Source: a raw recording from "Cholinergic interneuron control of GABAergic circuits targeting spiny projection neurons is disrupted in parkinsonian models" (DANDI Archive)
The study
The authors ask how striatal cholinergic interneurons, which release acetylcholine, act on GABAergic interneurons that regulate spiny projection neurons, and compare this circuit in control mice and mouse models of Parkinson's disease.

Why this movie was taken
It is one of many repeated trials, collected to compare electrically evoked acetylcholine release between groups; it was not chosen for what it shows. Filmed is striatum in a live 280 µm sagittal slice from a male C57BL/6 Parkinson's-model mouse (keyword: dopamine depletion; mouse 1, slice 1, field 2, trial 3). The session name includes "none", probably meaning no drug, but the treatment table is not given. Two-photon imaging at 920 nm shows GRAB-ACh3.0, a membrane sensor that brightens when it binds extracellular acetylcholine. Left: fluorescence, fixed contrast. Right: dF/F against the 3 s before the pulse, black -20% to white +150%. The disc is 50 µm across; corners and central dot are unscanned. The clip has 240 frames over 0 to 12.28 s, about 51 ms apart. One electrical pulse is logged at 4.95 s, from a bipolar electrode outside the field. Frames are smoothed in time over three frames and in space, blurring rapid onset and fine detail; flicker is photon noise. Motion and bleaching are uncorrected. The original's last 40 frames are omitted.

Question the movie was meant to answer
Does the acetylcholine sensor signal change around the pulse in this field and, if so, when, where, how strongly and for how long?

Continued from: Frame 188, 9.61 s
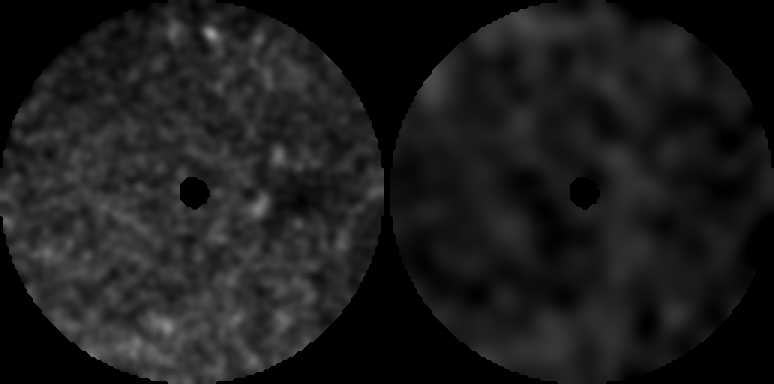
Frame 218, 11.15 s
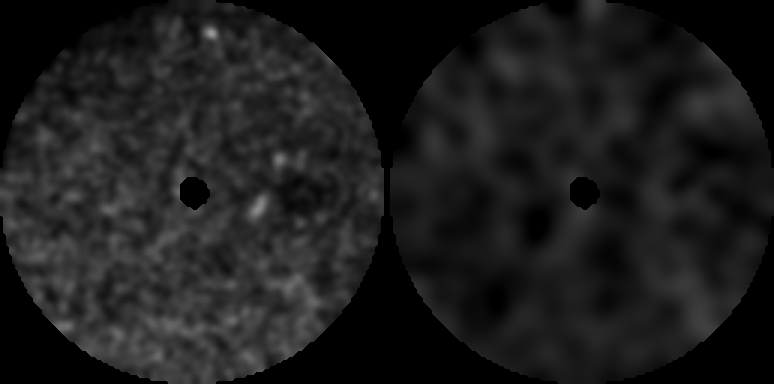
The neuropil stays at resting acetylcholine through about 6.2 s after the pulse, with no second synchronous release. The field averages 2-3% below baseline and hardly changes, so the downward creep has nearly stopped. Other fields of this study fall by a similar amount, which makes slow bleaching likelier than a loss of acetylcholine tone. As before the pulse, a flat signal could mean steady release matched by acetylcholinesterase or very little release; it cannot tell them apart.

The clearest fluctuation, a patch above and to the left of centre at 9.87 s, is gone by 10.12 s without spreading, so noise is likelier than local release.

The upper-left margin now has patches below baseline at 10.64 and 11.15 s, so a steady offset does not explain its earlier flicker well; slow or chance noise in dim tissue fits better. The gap and bright spots keep their places, so the tissue has not visibly shifted.

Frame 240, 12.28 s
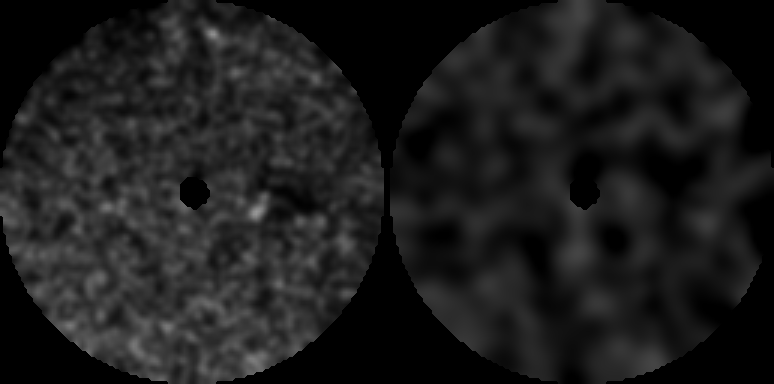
The neuropil ends the clip at resting acetylcholine, 7.3 s after the pulse, with no second synchronous release. The field averages about 3% below baseline, which mild bleaching can explain. Brighter patches above the centre at 11.71 s and near the upper-right rim around 11.92 s do not grow into a spreading rise, so noise remains likelier than local release.

The mottling is stronger at 12.28 s, and a patch below baseline appears beside the gap as a neighbouring bright spot fades. If the smoothing had fewer frames to average at the clip's end, noise would increase; a slight tissue shift could also contribute. One frame does not show falling acetylcholine tone.

Overall, one pulse evoked one near-synchronous, field-wide burst, peaking near 150% above baseline and then halving about every 0.2 s. Most was gone within a second, but a field-wide tail of about 10% took some 4 s to fade, and one small local rise near 7.2 s was probably spontaneous release. Probably acetylcholinesterase ended the main signal, with sensor unbinding shaping its decay. A single trial leaves any effect of dopamine loss untested.

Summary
Striatal cholinergic interneurons supply acetylcholine through densely branched axons. GRAB-ACh3.0 reports what reaches sensor-bearing membranes, while acetylcholinesterase normally clears it quickly. From 0 to 4.83 s the neuropil showed no synchronous release; tonic release cannot be judged because the map subtracts baseline. Around the pulse, cholinergic axons probably released together, through direct excitation or partly through recruited inputs. The sensor brightened centrally at 4.88 s, across the field by 4.93-4.98 s, and peaked near 150% above baseline at 5.04 s. The apparent centre-to-rim order fits edge-to-centre scanning plus smoothing better than spreading transmitter, and other fields show it too. By 5.14 s the signal was falling, then halved about every 0.2 s to about 18% at 5.70 s. It stalled near 10% from 5.9 to 6.4 s, fell to about 4% by 8-9 s and reached zero near 9.3 s. Enzymatic clearance, diffusion and sensor unbinding probably shape the decay. A small patch near the upper-right rim rose briefly again around 7.2 s; no second field-wide burst followed to 12.28 s.

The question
Yes: the sensor signal changes strongly around the pulse, and the movie answers most of the question clearly. The rise first appears at 4.88 s, slightly before the logged 4.95 s because of smoothing; 4.93-5.04 s show it filling the field. The map clips at +150%, but the fluorescence does not, and gives a smoothed peak of about 153% on average, about 145% in the centre and 160% at the rim. Frames 5.14-5.70 s show the fast decay; most of the response is over within a second, with a tail of several seconds. It is weakest at a few small structures. Exact onset and true spatial order are only partly answered. One trial cannot show whether dopamine loss altered release, or separate cholinergic release mechanisms.

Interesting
1. Poorly responding structures. The weakest responses lie over the bright spot on the gap's inner side and the upper bright spot, more than over the dark gap itself. The gap may be a soma, vessel or fibre bundle; the spots may be lipofuscin or internal sensor. Fairly sure they respond weakly, unsure of identity. Test: spectral imaging, saturating acetylcholine, cell and vessel labels.

2. A local rise near 7.2 s. Tissue about 15 µm across climbed from about 5% to 20% within 0.1 s and recovered by 7.5 s, while the rest stayed level. It is well above noise without visible movement, so spontaneous release from a few axons is likely, but it happened once. Test: long recordings without a pulse, with tetrodotoxin and a binding-dead sensor.

3. A slow tail. About 10% remained at 6.4 s, far more than a 0.2 s half-time predicts, and tended to be larger where the evoked response was larger. Five other fields, with smaller responses, lacked it. Lingering acetylcholine, unsynchronised release or sensor unbinding could cause it. Fairly sure it is there, unsure why; a focus shift is not fully excluded. Test: averaged trials, no-pulse controls, cholinesterase inhibitors (known to slow this sensor's decay, PMC13449880) and a binding-dead sensor.

